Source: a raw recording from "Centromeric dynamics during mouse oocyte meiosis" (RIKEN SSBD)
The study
Confocal time-lapses of mouse oocytes in meiosis, following SUMO, PIAS ligases, Sgo2 and PP2A at centromeres, and centromeric cohesion.

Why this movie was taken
It is one of a set of recordings of oocytes expressing tagged SUMO2 or SUMO3, in conjugatable (gg) or non-conjugatable (ga) form, or UBC9, the SUMO-conjugating enzyme. By its folder name, this oocyte expresses SUMO3ga, the form that cannot be attached to target proteins, so it probably serves as a comparison for the gg form. Green is the tagged SUMO; magenta is not named for this set and is probably H2B-mCherry (chromosomes). Each frame is a maximum projection of 10 planes 2.7 µm apart, so depth is lost. The field is 30 µm (0.085 µm per pixel), smaller than a whole oocyte. There are 15 frames about 9.41 min apart, 0 to 131.7 min from the start of this recording; one is missing and black. It is one of two recordings in the session, probably consecutive parts; the meiotic stage at the first frame is not recorded. Whole-field jumps are probably microscope re-centring. Images are smoothed, gamma 0.8, with fixed contrast per channel, so a weak channel may show mostly background; bleaching is uncorrected. It was not selected for what it shows and may be uneventful.

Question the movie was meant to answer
Where is non-conjugatable SUMO3 in the oocyte relative to the chromosomes, and does its distribution or level change over time?

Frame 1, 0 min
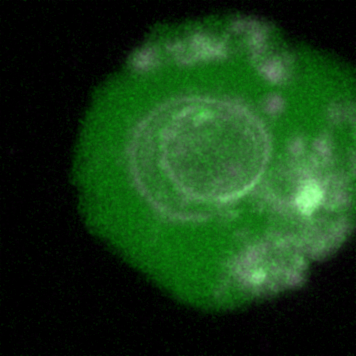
The system is a mouse oocyte expressing tagged SUMO3ga. Normally UBC9, often helped by PIAS ligases, joins SUMO's C-terminal diglycine to lysines on target proteins, including chromosomal proteins. The ga form cannot make that bond, so it can collect at a site only by non-covalent binding, such as through SUMO-interacting motifs, or by simple retention. The experiment asks where this free SUMO3 sits relative to chromosomes, and whether that changes as meiosis proceeds.

The oocyte appears to be in prophase I arrest, with its germinal vesicle intact. The SUMO3ga-filled body is roughly 25 µm across, far smaller than a whole oocyte (about 75-80 µm) but right for this nucleus. SUMO3ga fills the nucleoplasm and drops sharply at its edge, so it is strongly nuclear-enriched. Chromatin, taking the second marker as H2B, forms rims around a large nucleolus and clumps near the nuclear periphery, with no condensed individual chromosomes. The two rims are probably two nucleoli, or surfaces at different depths, overlapping in projection.

SUMO3ga is not uniform: it brightens along part of the inner rim, in a focus nearly 3 µm wide and in a smaller one of about 1.7 µm. Both foci coincide with the brightest chromatin clumps, so they may be non-covalent binding sites at chromocentres, though projection prevents firm colocalization. In other mouse oocytes, SUMO deposits at pericentromeric heterochromatin and along the heterochromatin rim, and typical PML bodies are absent (PMC9194678).

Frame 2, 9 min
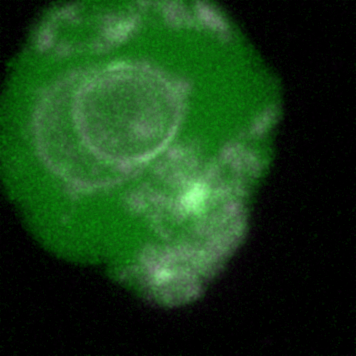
The germinal vesicle stays intact and the oocyte is still in prophase arrest, or at least has not yet broken down its nucleus. SUMO3ga remains confined behind a sharp boundary at similar brightness, and chromatin still rims the nucleolus without condensing into separate chromosomes.

Inside, the nucleus has rearranged. The large SUMO3ga focus sits about 4 µm further around the inner nucleolar rim, at roughly the same distance from it, and the chromatin-rich lobe carrying the smaller focus protrudes more. The SUMO3ga-rich arc of that rim keeps its orientation, so rigid in-plane rotation does not explain this; nuclear deformation or tilting probably contributes. In other studies of mouse oocytes, actin-driven cytoplasmic forces agitate the nucleus (PMC9424315), a possible cause here.

Both foci persist on their chromatin clumps, suggesting stable non-covalent binding sites. The smaller keeps its brightness; the larger is at the top of the display range at both times, so a small change in it cannot be read. The two rims have also shifted slightly apart, supporting separate surfaces overlapping in projection.

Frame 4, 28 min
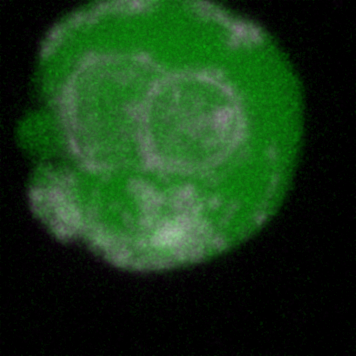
The nucleus is still intact, but SUMO3ga is losing its concentrated sites. The large focus and the one in the chromatin lobe stay bright at 19 min. By 28 min the first is a dimmer, broader patch, the second no longer stands out from its chromatin, and the bright arc on the nucleolar rim, already weaker at 19 min, has faded too. The large focus lost at least half its excess over the nucleoplasm, while the chromatin clump beneath it dimmed only slightly and nucleoplasmic SUMO3ga did not fall. Bleaching or a shift in sampled depth therefore explains little of this, and release of SUMO3ga from heterochromatin fits better, perhaps as the oocyte prepares to resume meiosis. In other mouse oocytes, SUMO leaves pericentromeric heterochromatin under proteotoxic stress (PMC9194678), so this association can be reversible.

The envelope keeps deforming: the old chromatin lobe flattens while a chromatin-poor bleb about 4 µm wide pushes out elsewhere, yet SUMO3ga stays confined. Chromatin looks patchier around the rims, without separate chromosomes. The rims now lie nearly side by side, so they are more likely two nucleoli than surfaces of one.

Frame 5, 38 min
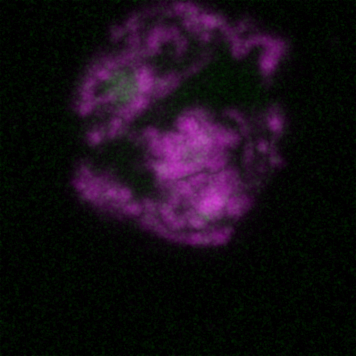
The oocyte has resumed meiosis: its germinal vesicle broke down between 28 and 38 min. Most of the SUMO3ga that filled the nucleus at 28 min has left, with only a faint haze still marking the former nuclear region. The surroundings rise slightly, by roughly 2% of the former nuclear signal, while the chromatin marker has not faded, so release and dilution into the cytoplasm fits better than bleaching. A 25 µm nucleus holds only about 3% of the volume of a typical oocyte, so mixing alone could cause most of this drop. CDK1 activation, which drives envelope breakdown in mouse oocytes, is the probable trigger.

The nuclear envelope, with import, was therefore holding most SUMO3ga in place. A minority stays behind on chromatin: the remaining signal follows the chromatin marker, with brighter spots in the main mass about as strong as a diffuse 3 µm patch beside the other strands. As SUMO3ga cannot be conjugated, this residue is probably held non-covalently, or is slow to diffuse out of dense chromatin and nucleolar remnants.

Both nucleolar rims have gone, suggesting nucleolar disassembly. Chromatin is brighter and clumpier, drawn into a large mass plus peripheral strands, consistent with condensation, though individual chromosomes are not yet resolved.

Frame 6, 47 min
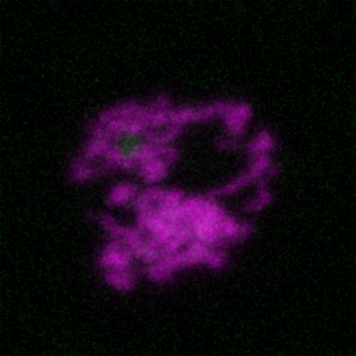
The oocyte's chromatin has drawn in about 10-20 min after nuclear breakdown. The chromatin marker spans roughly 17 µm along the axis that measured at least 20 µm at 38 min, while the width stays near 18 µm, so the inward movement is uneven; tilting in projection could contribute. A rounded clump of about 2 µm now stands apart from the large mass, consistent with ongoing condensation, but bivalents are still not resolved. Human and pig oocytes pull their chromosomes into a tight cluster after breakdown, but mouse oocytes do not (PMC10014578). A modest contraction is therefore as expected, probably from loss of the envelope and early microtubule forces.

SUMO3ga keeps dispersing: the faint haze in the gaps between chromatin strands has nearly reached background. The signal over chromatin has fallen to about a third of its 38 min excess, yet remains visible on the main mass. The brightest residue is a patch that has shrunk from about 3 to 2 µm and dimmed. It lies in a chromatin-poor gap, favouring a dissolving nucleolar or other nuclear remnant, whereas the rest appears to sit on chromatin. No array of centromere-like SUMO3ga foci appears, as expected if enrichment there requires conjugation, though weak signal could be missed.

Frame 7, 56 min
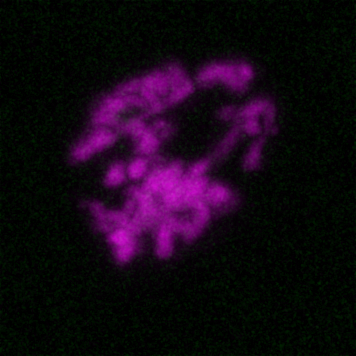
The oocyte is now condensing its chromatin into discrete bodies, about 20-30 min after nuclear breakdown. A second rounded clump, about 1.7 µm across, has separated from the edge of the large mass beside the one seen at 47 min. A short rod juts from the opposite side, and the long peripheral strand has broken, leaving a detached piece 4-5 µm long. These are probably bivalents, or small groups of them, being compacted by condensin and CDK1-driven changes; most of the 20 expected still overlap in projection.

Gathering has not progressed: chromatin still spans roughly 17 by 18 µm around a chromatin-poor space, possibly where a nucleolus lay. Condensation is therefore outpacing congression here, and no spindle-like alignment is visible.

SUMO3ga's last patch has dimmed until it is no brighter than the faint residue on chromatin. That residue has more than halved again but still lies slightly above background over the main mass. Free SUMO3 is therefore leaving chromatin gradually while it condenses, consistent with weak, reversible binding or slow escape, and no new chromosomal foci form.

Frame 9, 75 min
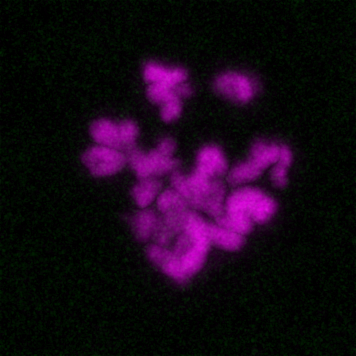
The oocyte has now resolved much of its chromatin into separate, compact chromosomes, about 40-45 min after nuclear breakdown. The broad chromatin band beside the former nucleolar space has split into distinct clusters. The thin strand that crossed this space is gone, and the detached piece has shortened from nearly 5 to about 3.5 µm while thickening. Thick rods, hooks and bent shapes with clearer edges are probably bivalents, their homologs still joined by chiasmata, though overlap prevents counting all 20. The brighter chromatin marker fits tighter packing, probably by condensin, with topoisomerase II helping to disentangle neighbours. In control mouse oocytes, chromosomes also individualize within an hour of breakdown (PMC4501430).

The chromosomes have moved relative to one another but not gathered: they still span roughly 18 by 19 µm. This suggests early prometaphase I, with neither an organized chromosome belt nor metaphase alignment evident.

The faint SUMO3ga residue on chromatin at 56 min has now fallen almost to background, with no visible chromosomal or centromere-like foci. Condensation therefore goes with loss of the last retained free SUMO3, and does not recruit more.

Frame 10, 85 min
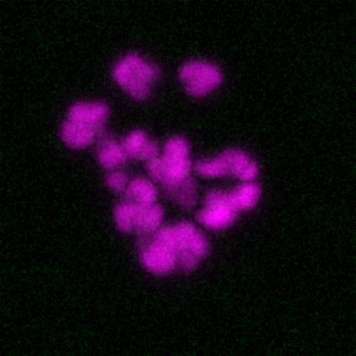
The oocyte is continuing to condense and individualize its chromosomes about 45-55 min after nuclear breakdown. The lobed cluster across the former nucleolar space has drawn in its tail, rounding from about 5 to 4 µm long, and the detached piece beside it has become stubbier. Within the main mass, dark gaps now separate thick, bilobed or bent bodies where chromatin overlapped at 75 min. Continued condensin-driven shortening probably contributes, though bivalents turning in projection could also change their outlines.

The chromosomes are also rearranging: the middle of the main mass has thinned, leaving more chromatin around its edges, while the overall spread is nearly unchanged at about 17 by 19 µm. In other mouse oocyte studies, a growing microtubule ball carries chromosomes outward onto its surface before they form a belt; an early version could explain this opening, but microtubules are unlabelled.

SUMO3ga remains near background, without foci on the better-separated chromosomes.

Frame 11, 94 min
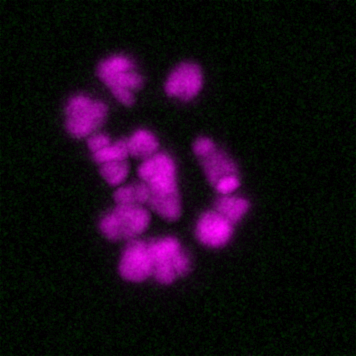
The oocyte is now reorienting and spreading its condensed chromosomes without gathering them, about 55-65 min after nuclear breakdown. The curved rod beside the central cluster has swung to a steep angle and straightened, while its bilobed neighbour has resolved into a compact 3 µm body and a fainter one. A chromatin-free channel 2-3 µm wide now separates them from the central cluster. Neighbouring chromosomes shifted by different amounts, so this is not simple drift. Dynamic microtubules and motors probably push and turn them. The array is slightly narrower and longer, about 16 by 20 µm, with no belt. A central cluster persists, so the opening is not clear evidence of a microtubule ball, although projection could place surface chromosomes there.

The straightened rod, probably a bivalent, has a chromatin-bright end, perhaps pericentromeric heterochromatin or an overlapping chromosome. SUMO3ga shows no focus there or elsewhere and stays near background, so free SUMO3 still shows no detectable chromosome enrichment.

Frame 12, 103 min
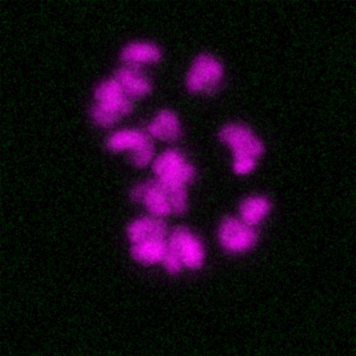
The oocyte is still rearranging condensed chromosomes without aligning them, about 65-75 min after nuclear breakdown. Once shared drift is discounted, neighbours moved differently: the straight rod pulled about 2 µm clear of the pair it nearly touched and bent into a shorter curve, while that pair barely changed spacing. Dynamic microtubules and motors probably exert these local pushes and pulls. The rod's chromatin-bright end moved with it, favouring part of the same bivalent over a chance overlap, although it stands out less now.

Elsewhere, one peripheral cluster resolved into two bodies, an outer compact bar about 3 µm long that is only partly separated from its neighbour, and the multilobed group beside the central cluster resolved into a hook. The chromatin-free channel widened to about 3-4.5 µm beside the central cluster, yet the array still spans roughly 15 by 20 µm. This could reflect an expanding microtubule ball, but the central cluster remains and no belt is evident, so early prometaphase I still fits.

SUMO3ga stays near background, with no chromosomal foci.

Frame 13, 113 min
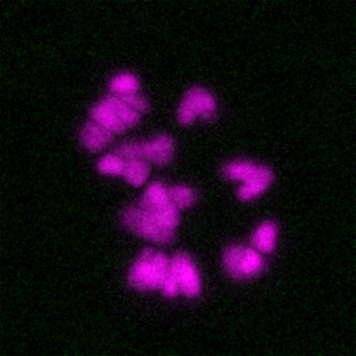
The oocyte is now spreading its chromosomes sideways, about 75-85 min after nuclear breakdown. Once shared drift is discounted, the groups on either side of the chromatin-free channel moved about 1 µm apart, widening the array from about 15 to 17 µm while its length stayed near 19-20 µm. The channel beside the central cluster opened to about 4-6 µm, except where a lobe of the cluster projects into it, and a narrow gap now separates that cluster from the pair at the array's end. Opposed movement fits an expanding microtubule ball better than earlier frames did, but a central cluster persists, tilting could contribute, and no belt is evident.

Individual chromosomes also turned or flexed: the curved rod folded into a sharp V, and the isolated oval now shows two arms, as expected for bivalents seen from changing angles. The bar at the array's edge lies closer to its neighbours and looks rounder, as a chromosome turning end-on would.

SUMO3ga remains near background, with no chromosomal foci.

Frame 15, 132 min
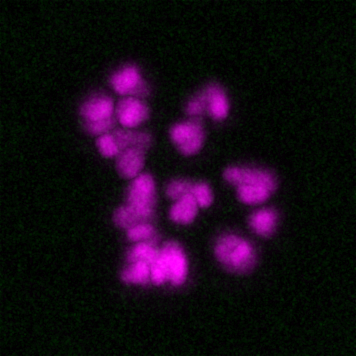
The oocyte is breaking up its central chromosome cluster and separating bivalents, about 95-105 min after nuclear breakdown. A three-lobed group, probably one or two bivalents, loosened from the cluster by 122 min and now lies beyond a gap of about 1 µm. Another compact body moved about 2.5 µm from the neighbouring group toward the isolated two-armed chromosome. Across the channel, the pair that had stayed together since 94 min came apart after 122 min, opening a gap of about 1 µm, and its smaller member now lies against the V-shaped chromosome. One peripheral cluster resolved into three rounded bodies, so condensation and chromosome turning probably continue.

The overall span hardly changed, at about 17 by 19 µm, and the three-lobed group entered the former channel. The widening seen at 113 min therefore did not continue, weakening it as evidence for an expanding microtubule ball; local microtubule and motor forces still fit. The remaining chromosomes form a ragged column along one side, but others lie well outside it, so neither a belt nor metaphase alignment is evident. In control mouse oocytes, congression into a belt begins only about 2 h after breakdown (PMC4501430), so this is not late.

SUMO3ga stays near background to the end, with no detectable recruitment to condensed chromosomes.

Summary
SUMO3ga cannot be conjugated, so it can concentrate only through import, retention or non-covalent binding. At 0 min the oocyte was probably in prophase arrest: SUMO3ga filled an intact germinal vesicle, with brighter foci on dense chromatin clumps and along a nucleolar rim. The nucleus deformed, and the foci dimmed by 28 min. The germinal vesicle broke down between 28 and 38 min, probably triggered by CDK1. Most SUMO3ga left the nuclear region, consistent with dilution into the cytoplasm, and the nucleolar rims disappeared. A minority stayed on chromatin and in one patch, fading through 47 and 56 min to near background by 75 min.

Chromatin (presumed H2B) drew in slightly by 47 min, then condensed into compact bodies by 75 min, probably bivalents shaped by condensin. From 85 to 132 min these turned, separated and moved relative to one another, probably under microtubule and motor forces. Their spread stayed roughly 15-18 by 19-20 µm. The movie ended about 95-105 min after breakdown without a clear belt or metaphase alignment, so probably in early prometaphase I.

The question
The movie answers it partly. Before breakdown (0-28 min), SUMO3ga is strongly nuclear, mostly diffuse, with a few foci over dense chromatin. Its local level falls sharply between 28 and 38 min. From 38 to 56 min a weak signal still follows chromatin, falling from very roughly a fifth to a few percent of the former nuclear level. From 75 to 132 min it stays near background, with no detectable enrichment on chromosomes or at centromere-like sites. The 0, 38-56 and 75-132 min frames show this best.

Redistribution is clear, but total level is not: most of the cytoplasm lies outside the field and bleaching is uncorrected. Bleaching is not the main cause, since the weak signal in the surroundings rises rather than falls after breakdown. Fixed contrast could hide weak foci, projection limits colocalization, and no centromere marker is present. Two other SUMO3ga oocytes from the session also lost nearly all chromosomal signal, whereas one SUMO3gg oocyte kept a bright focus on chromatin to the end. This supports a need for conjugation, but contrast is set per movie, the focus was not repeated at each chromosome, and more SUMO3gg oocytes are needed. Later stages were not seen.

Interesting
1. SUMO3ga left its foci by 28 min, before the envelope visibly opened, while the chromatin clump under the main focus stayed. Release from heterochromatin may precede breakdown. Confidence is moderate here but low in general: one sister oocyte kept its foci to the last frame before breakdown, and another lost them when the nucleus was already leaking. Mouse oocytes lack typical PML bodies, and SUMO sits at pericentromeric heterochromatin (PMC9194678). Test with full-depth, faster imaging alongside pericentromeric, nucleolar and CDK1-activity markers, with and without CDK1 inhibition.

2. Some SUMO3ga outlasted nuclear release, following chromatin at 38 min and fading over the next 20-40 min; one patch in a chromatin-poor gap was the brightest residue at 47 min. Both sister SUMO3ga oocytes show a similar residue. The delay is clear; whether it is binding or slow escape from dense chromatin and nucleolar remnants is a guess. Test with nucleolar markers, FRAP, a SUMO3ga mutant unable to bind SUMO-interacting motifs, and an inert protein of similar size.

3. Chromosomes individualized and rearranged without lasting gathering. This is probably normal: mouse oocytes do not form the tight cluster of human and pig oocytes (PMC10014578), and controls individualize within an hour and begin a belt only about 2 h after breakdown (PMC4501430). Another SUMO3ga oocyte, recorded from prometaphase, did form a belt. Confidence is moderate; a subtle delay cannot be excluded. Test by imaging labelled microtubules and kinetochores for longer in uninjected, SUMO3ga and SUMO3gg oocytes.

